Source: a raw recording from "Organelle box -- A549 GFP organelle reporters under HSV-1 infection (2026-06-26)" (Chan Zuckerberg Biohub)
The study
Live human A549 lung adenocarcinoma cells, each well carrying one GFP-tagged organelle marker, are left uninfected or given mCherry-tagged herpes simplex virus 1 (HSV-1) at MOI 3 and filmed on a spinning-disk confocal.

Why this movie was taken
It is one of 32 infected fields (wells B1, C1) with this marker, collected alongside 9 uninfected fields (A1) as a general archive; it was not chosen for what it shows. This field is from well C1. Four panels of the same field: top left, GFP-NPM1 (nucleolus marker), maximum projection that may not span the full cell depth; top right, label-free phase reconstructed from brightfield, one plane; bottom left, viral mCherry, which fills infected cells, one plane; bottom right, Hoechst (DNA), one plane. There are 7 frames, at 0, 3, 6, 9, 12, 15 and 18 h after virus was added; 0.352 µm per pixel. Contrast is fixed, with gamma 0.7; the brightest parts can saturate. Bleaching, drift and focus are uncorrected. Cells can move, divide or detach unseen between frames.

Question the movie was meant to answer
No specific question is stated; in general, do the NPM1 signal, DNA stain, cell shape and viral mCherry change over 18 h after virus is added, and if so when and in which cells?

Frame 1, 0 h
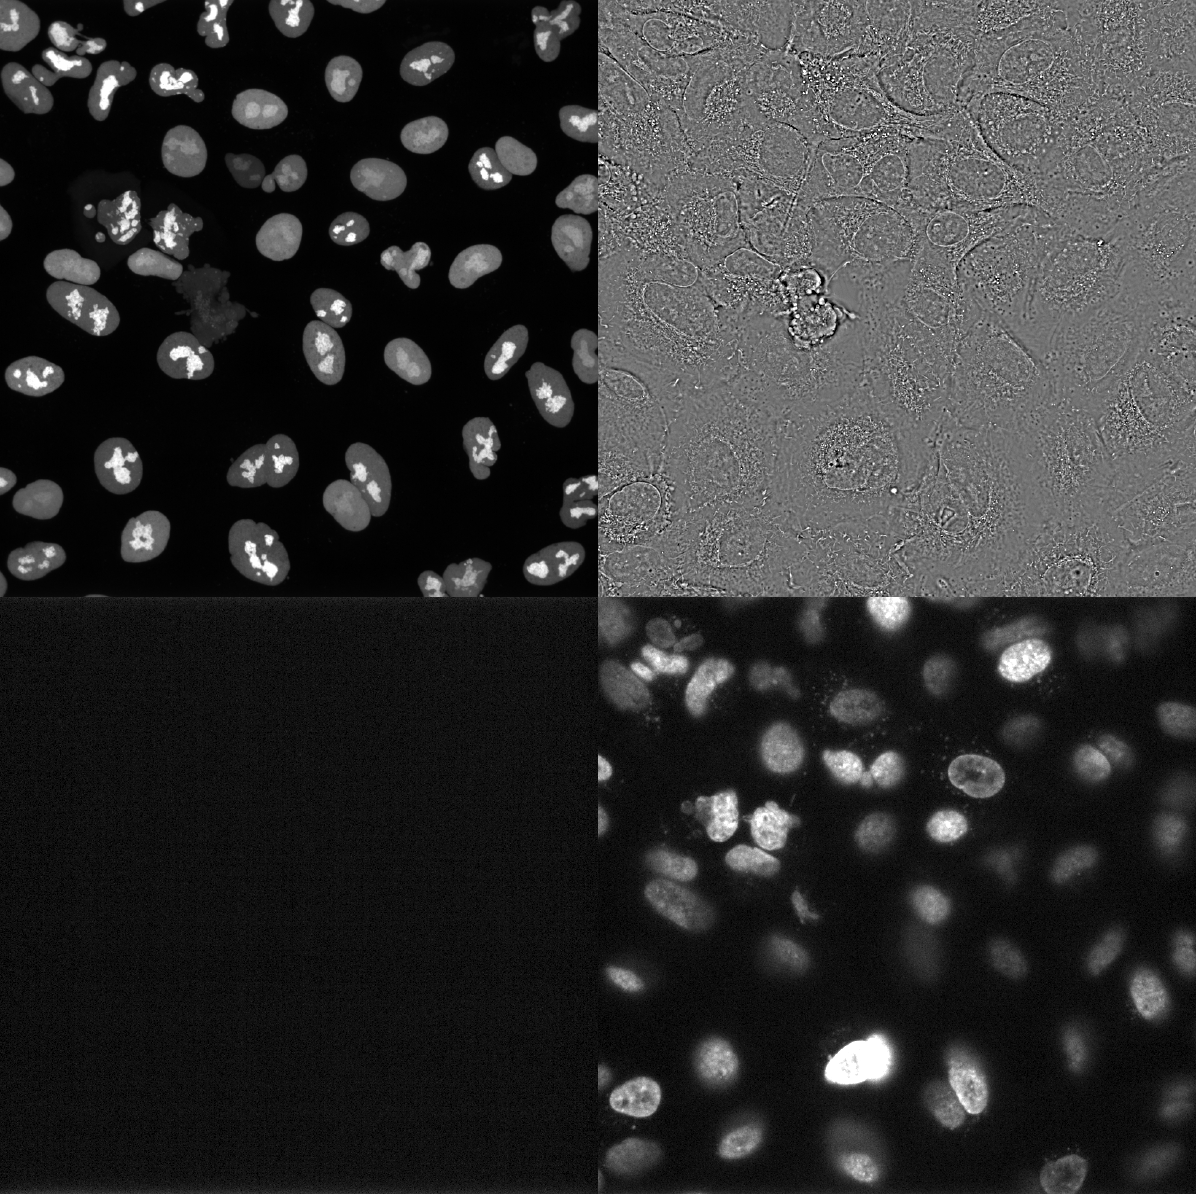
These A549 cells are an adherent epithelial monolayer whose nucleoli build ribosomes. NPM1 concentrates in the outer granular component of the nucleolus, where pre-ribosomes mature, and exchanges continuously with a nucleoplasmic pool, so its distribution reports nucleolar organisation. HSV-1 also uses the nucleus: in other work, its genome enters through nuclear pores, replicates in expanding compartments that push host chromatin outward, and disturbs nucleoli. The experiment asks whether and when such changes accompany viral mCherry expression.

At 0 h no cell shows detectable mCherry, as expected before viral genes have had time to be expressed. Most cells are spread flat, and many hold NPM1 in bright, lobed nucleoli. Others already have mostly nucleoplasmic NPM1 with only faint nucleoli, perhaps reflecting reporter level or cell state; diffuse NPM1 alone therefore cannot be read as infection. Several nuclei are lobed or accompanied by small DNA-containing bodies, suggesting earlier division errors or nuclear damage. One knobbly, rounded cell or pair has weak NPM1 spread beyond any nuclear outline and a small, irregular DNA mass. It may be in mitosis, when nucleoli disassemble, or dying; one frame cannot decide. Hoechst intensity varies widely, partly because the single plane cuts nuclei at different heights.

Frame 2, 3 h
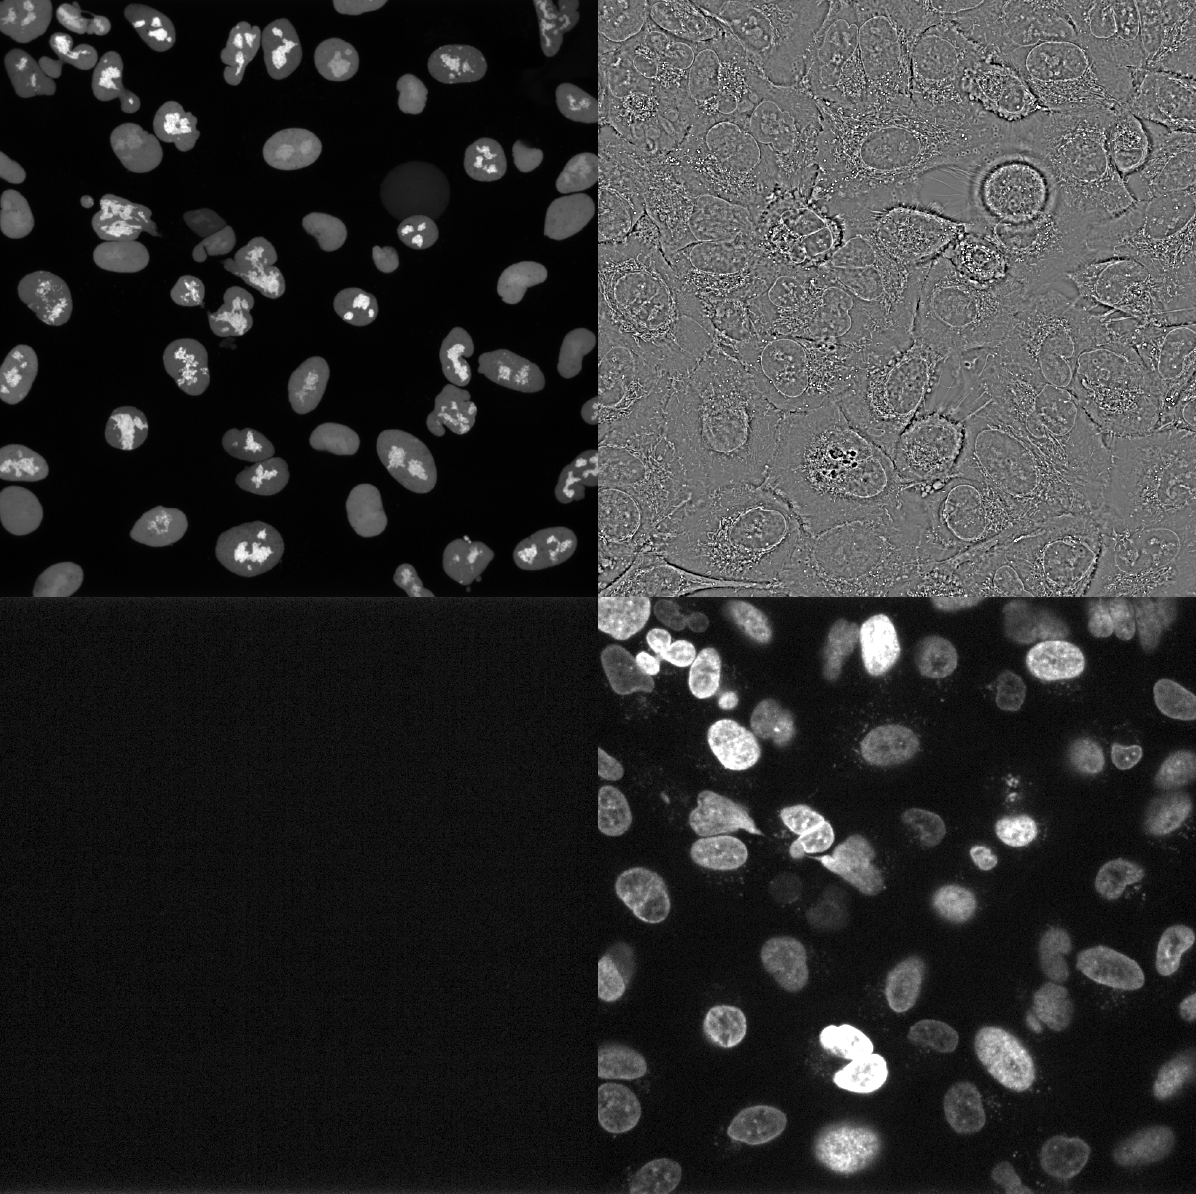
Infection has not become visible by 3 h: no cell shows mCherry above background. This does not exclude virus entry or early gene expression, because reporter protein must accumulate before it is detectable. Many cells keep bright, lobed NPM1, but nuclei with almost uniform NPM1 have risen from about 9% to 31%, as if the weak nucleoli of already diffuse cells have faded. Uninfected fields reached only 4–11% by 3 h, so this may be an early effect of infection, though they lie in another well.

The clearest change looks like ordinary division. Where the knobbly cell or pair lay, two small nuclei now carry compact, NPM1-rich nucleoli, so late mitosis with nucleoli rebuilt in the daughters is now likelier than death, though the gap hides the sequence. Another cell has rounded smoothly and holds dim NPM1 throughout, probably because it has entered mitosis and dispersed its nucleoli; only two small DNA clusters lie in the Hoechst plane.

The two misshapen nuclei near that division site have moved apart and drawn out DNA-containing tails pointing toward each other. Dim NPM1 filled the cytoplasm around both at 0 h, so they may be recent sisters joined by a chromatin bridge. The sharper, brighter Hoechst elsewhere probably reflects focus or dye uptake rather than viral chromatin remodelling.

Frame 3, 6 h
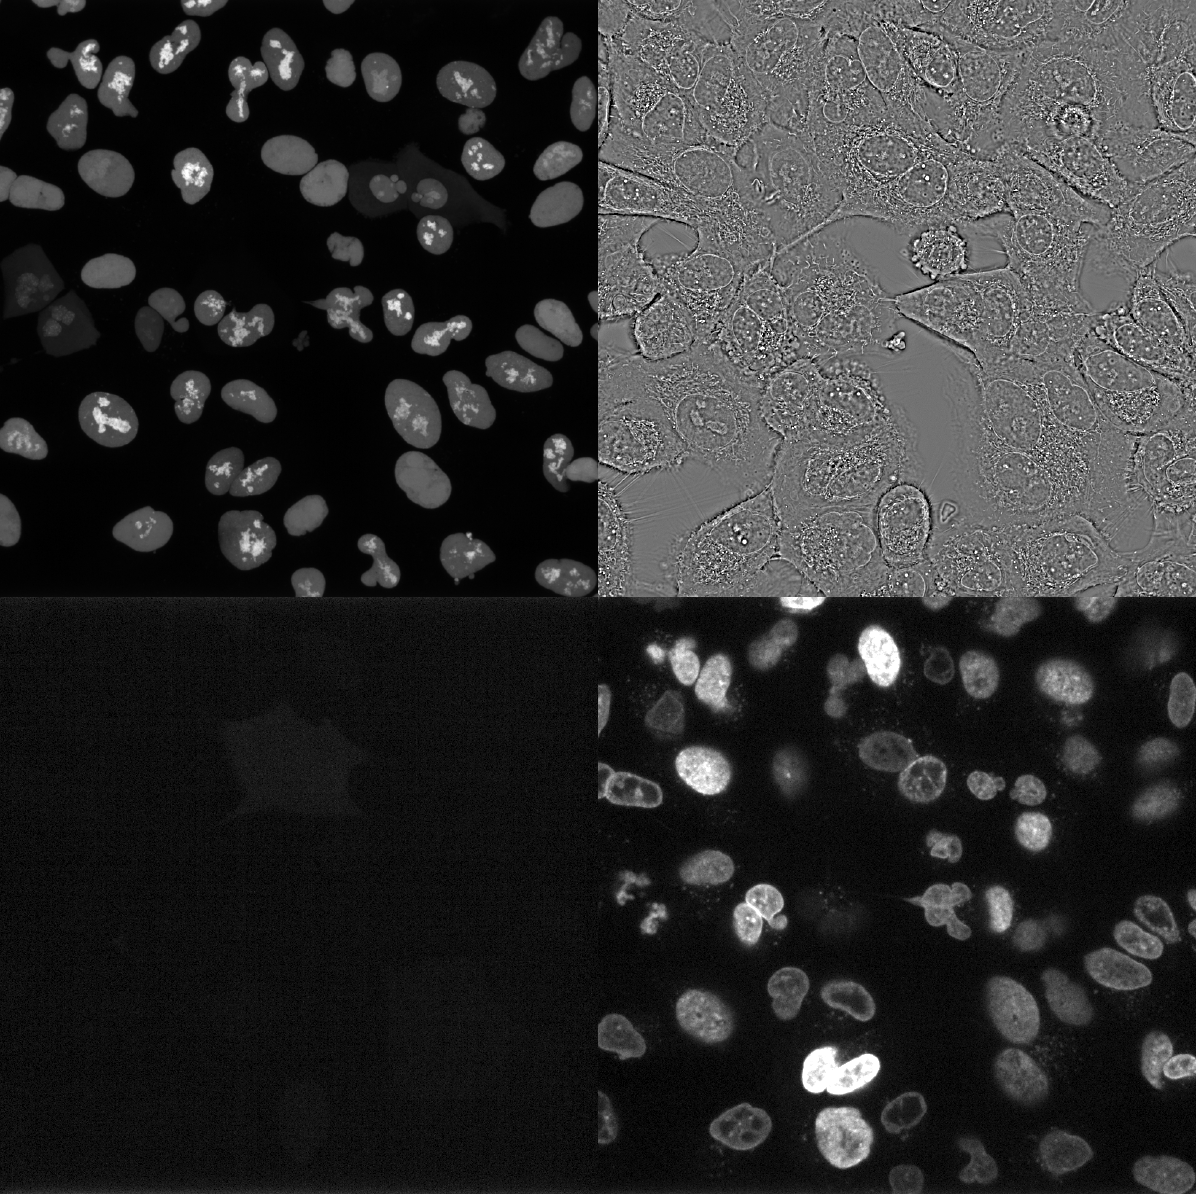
HSV-1 gene expression has become detectable. mCherry clearly fills one angular cell area holding two adjoining nuclei, possibly one binucleate cell, and at a half to a third of that level it is just visible in a large area beside the central gap and in an oval cell near the lower gap. Both nuclei of the angular area have smooth NPM1, and one carries DNA at its rim and in thin internal strands, as expected if viral replication compartments are displacing chromatin. At least one was probably NPM1-diffuse earlier, so the virus cannot be credited with all the dispersal. More nuclei now look hollow in Hoechst. The oval cell's is one of them, so hollowing and the first reporter coincide there; another hollow, NPM1-diffuse nucleus has no detectable mCherry, so infection may precede the reporter, although focus also affects this appearance.

Division continues. The smooth rounded cell has given way to two small nuclei sharing dim cytoplasmic NPM1, supporting mitosis; nucleoli are re-forming. Another neighbouring pair has clumped DNA and dispersed NPM1, probably late or faulty mitosis.

Gaps have opened in the monolayer, from about 1% to 6% of the field, suggesting retraction, and a shrunken, blebbed cell may be dying. Neither can yet be tied to infection.

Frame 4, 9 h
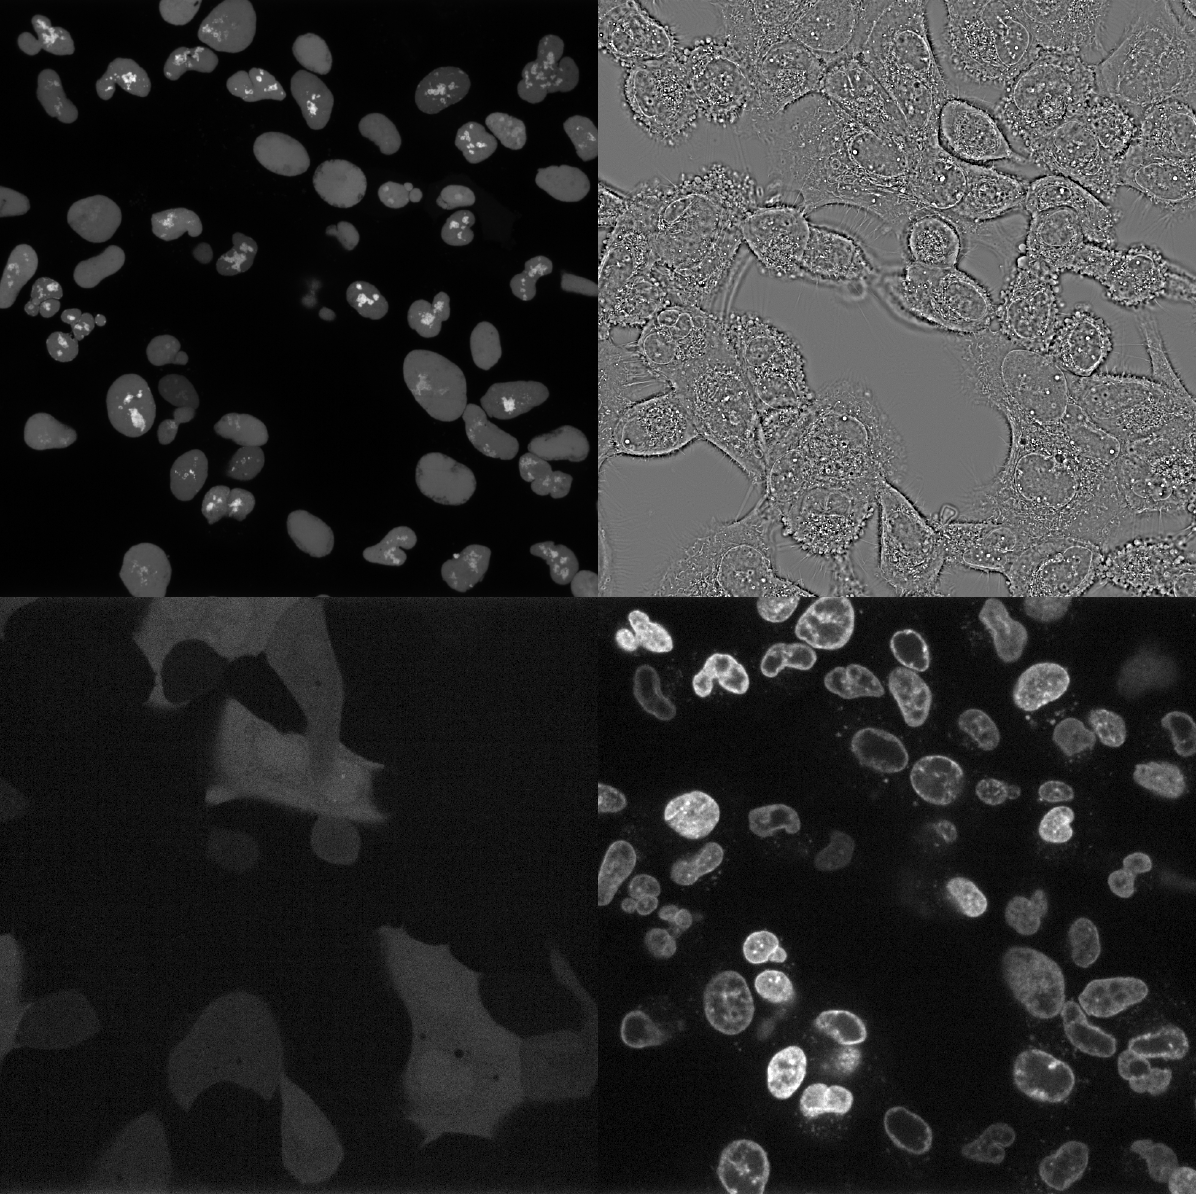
HSV-1 gene expression has spread from one clearly positive area and a few barely detectable ones to cells holding about a third of the nuclei, and the first area is now seven to nine times further above background. The oval cell near the lower gap, hollow and faintly positive at 6 h, is now clearly positive, and its DNA has become a cleaner rim; nuclear change there accompanied the first reporter rather than visibly preceding it. In the large area beside the central gap, one nucleus has moved from textured DNA to a peripheral rim with bright clumps and lost its faint NPM1 foci; its neighbour still has nucleoli, though dimmer. Replication compartments probably displace chromatin while NPM1 leaves nucleoli, at different rates in each nucleus.

Gaps have widened to about 15% of the field and many cells are narrower or rounded. Some mCherry-positive cells remain flat and some dark cells have contracted, so retraction does not simply track reporter level. Where the blebbed cell lay, a smooth, rounded, mCherry-positive cell now sits, probably the same cell; if so it survived, and its blebbing was not terminal.

The clumped mitotic pair has apparently become multilobed nuclei with small satellites and rebuilt nucleoli, favouring faulty segregation. The other daughters have largely cleared cytoplasmic NPM1, consistent with nuclear re-import, though one keeps a faint cytoplasmic pool.

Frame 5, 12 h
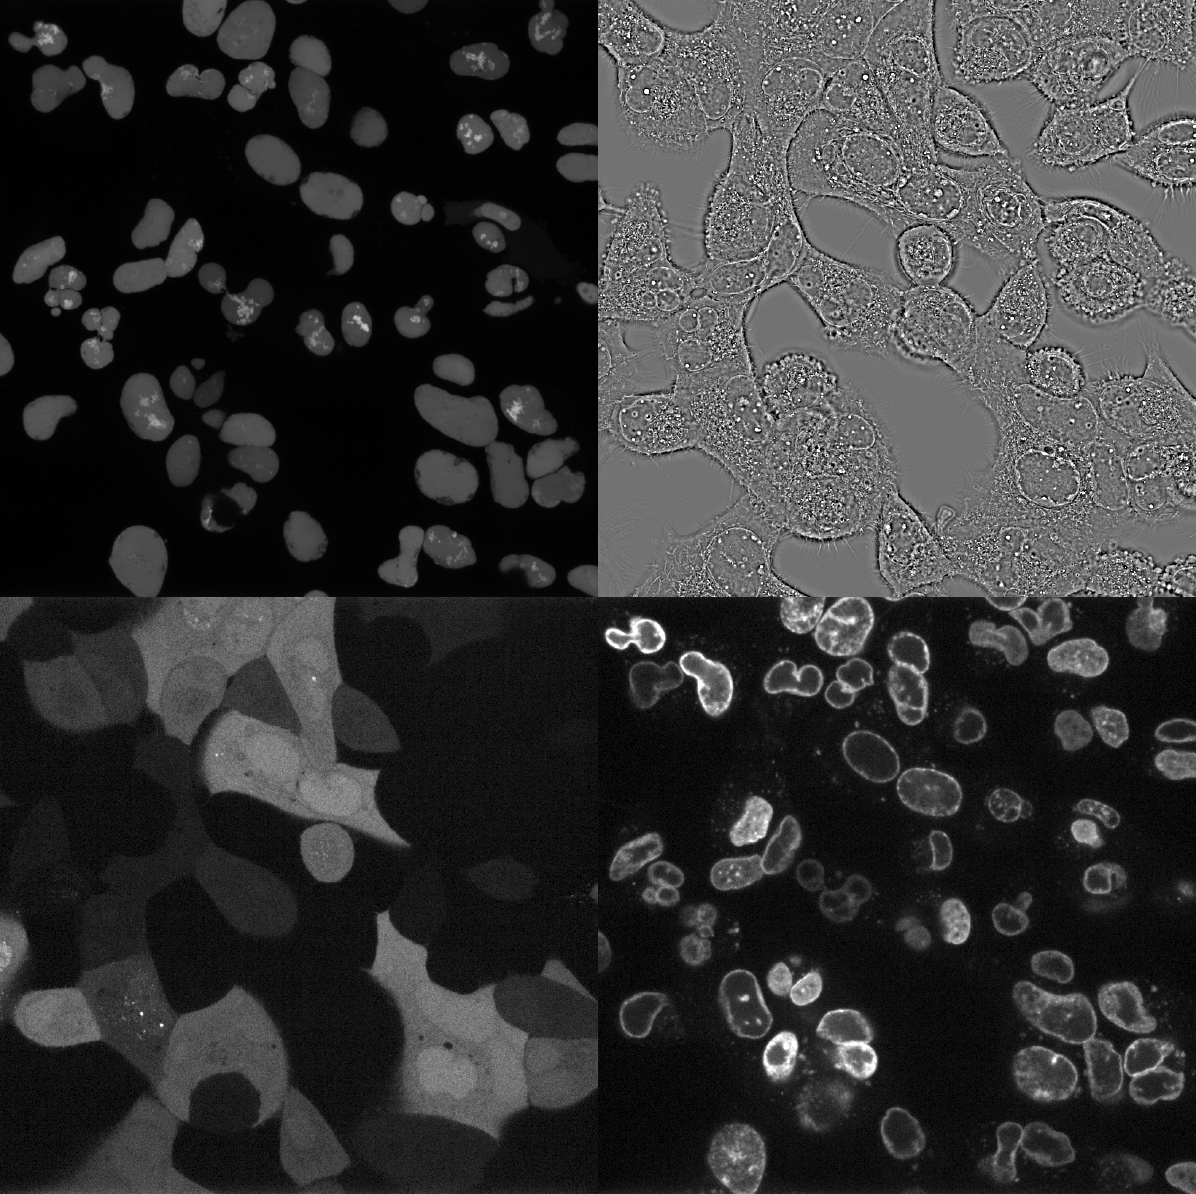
HSV-1 gene expression is now accelerating: the first mCherry-positive cells have brightened sharply and many dark neighbours have become positive, so that more than half of the nuclei lie in positive cells. In the brightest cells, nuclei now outshine cytoplasm, suggesting nuclear reporter accumulation, although organelles that exclude mCherry could contribute.

Nuclear remodelling is catching up. Beside the central gap, the nucleus that still held dim nucleoli at 9 h now has smooth NPM1 and a DNA rim. In the first positive area, one nucleus has become an almost empty ring of DNA, consistent with replication compartments enlarging and merging, while its partner keeps as much mottled DNA in its interior as at 9 h; displacement is uneven even within one area. A newly faint-positive cell near the lower-left gap has a hollowed nucleus with DNA clumps inside, yet retains broken, dimmer nucleolar NPM1. Chromatin displacement can therefore precede complete NPM1 dispersal. About 40% of mCherry-dark nuclei keep prominent nucleoli, against about 12% of positive ones, and dark nuclei mostly keep textured DNA, supporting a link to infection; other dark nuclei are already NPM1-diffuse.

Retraction is not simply progressive: some gaps have partly closed while another opened among dark cells, and strongly positive cells remain spread.

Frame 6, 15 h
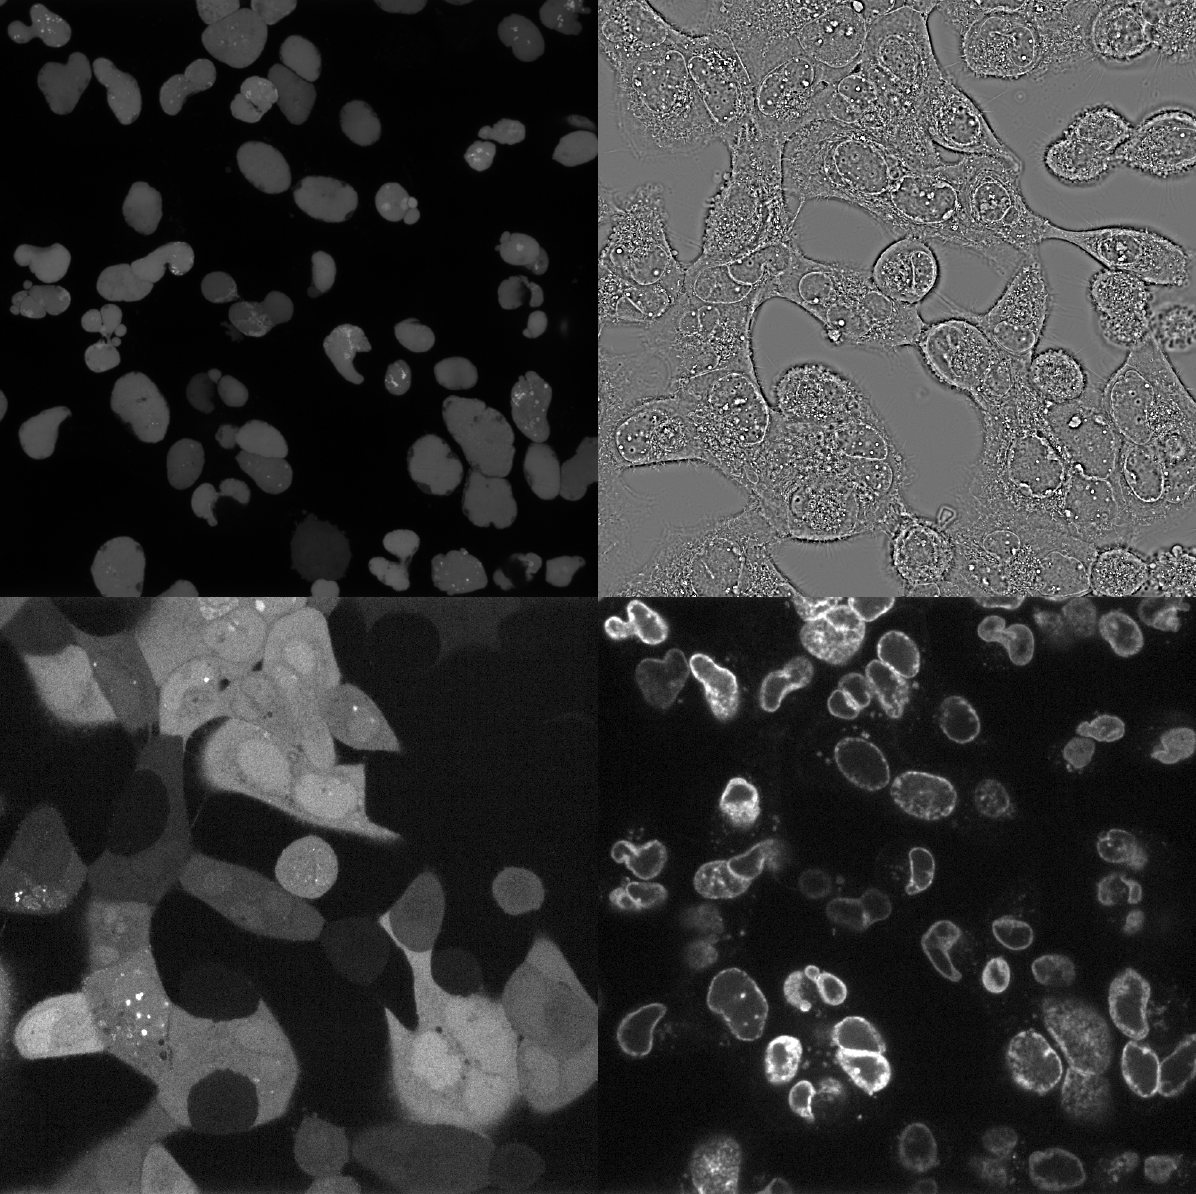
HSV-1 has moved from scattered and dim cells to broad reporter expression: most cells dim at 12 h are now about two to four times brighter, while the first angular area has brightened little, so later cells are catching up. The punctate cell beside the lower-left gap now carries larger, brighter mCherry spots. Nearly all of their area overlies the nucleus, mostly its DNA-poor interior, so the reporter is probably collecting in intranuclear bodies or aggregates.

Nucleolar breakdown follows. That same punctate cell, whose chromatin was displaced while NPM1 remained nucleolar, now has almost uniform NPM1 around retained DNA clumps, supporting that order. Bright nucleoli have become scarce elsewhere, even in some mCherry-dark cells. Nucleoplasmic NPM1 persists, and uninfected cells filmed over the same hours keep bright nucleoli, so bleaching does not explain the loss; some dark cells may be infected below detection.

The oval mCherry-positive cell near the lower edge appears to have rounded, with dim NPM1 now filling it although a DNA rim persists. NPM1 over its nucleus has fallen about fourfold and its mCherry has stopped rising while neighbours brighten. This suggests leakage through a damaged nuclear envelope in a failing cell rather than mitosis. Contraction of dark cells at upper right remains unexplained.

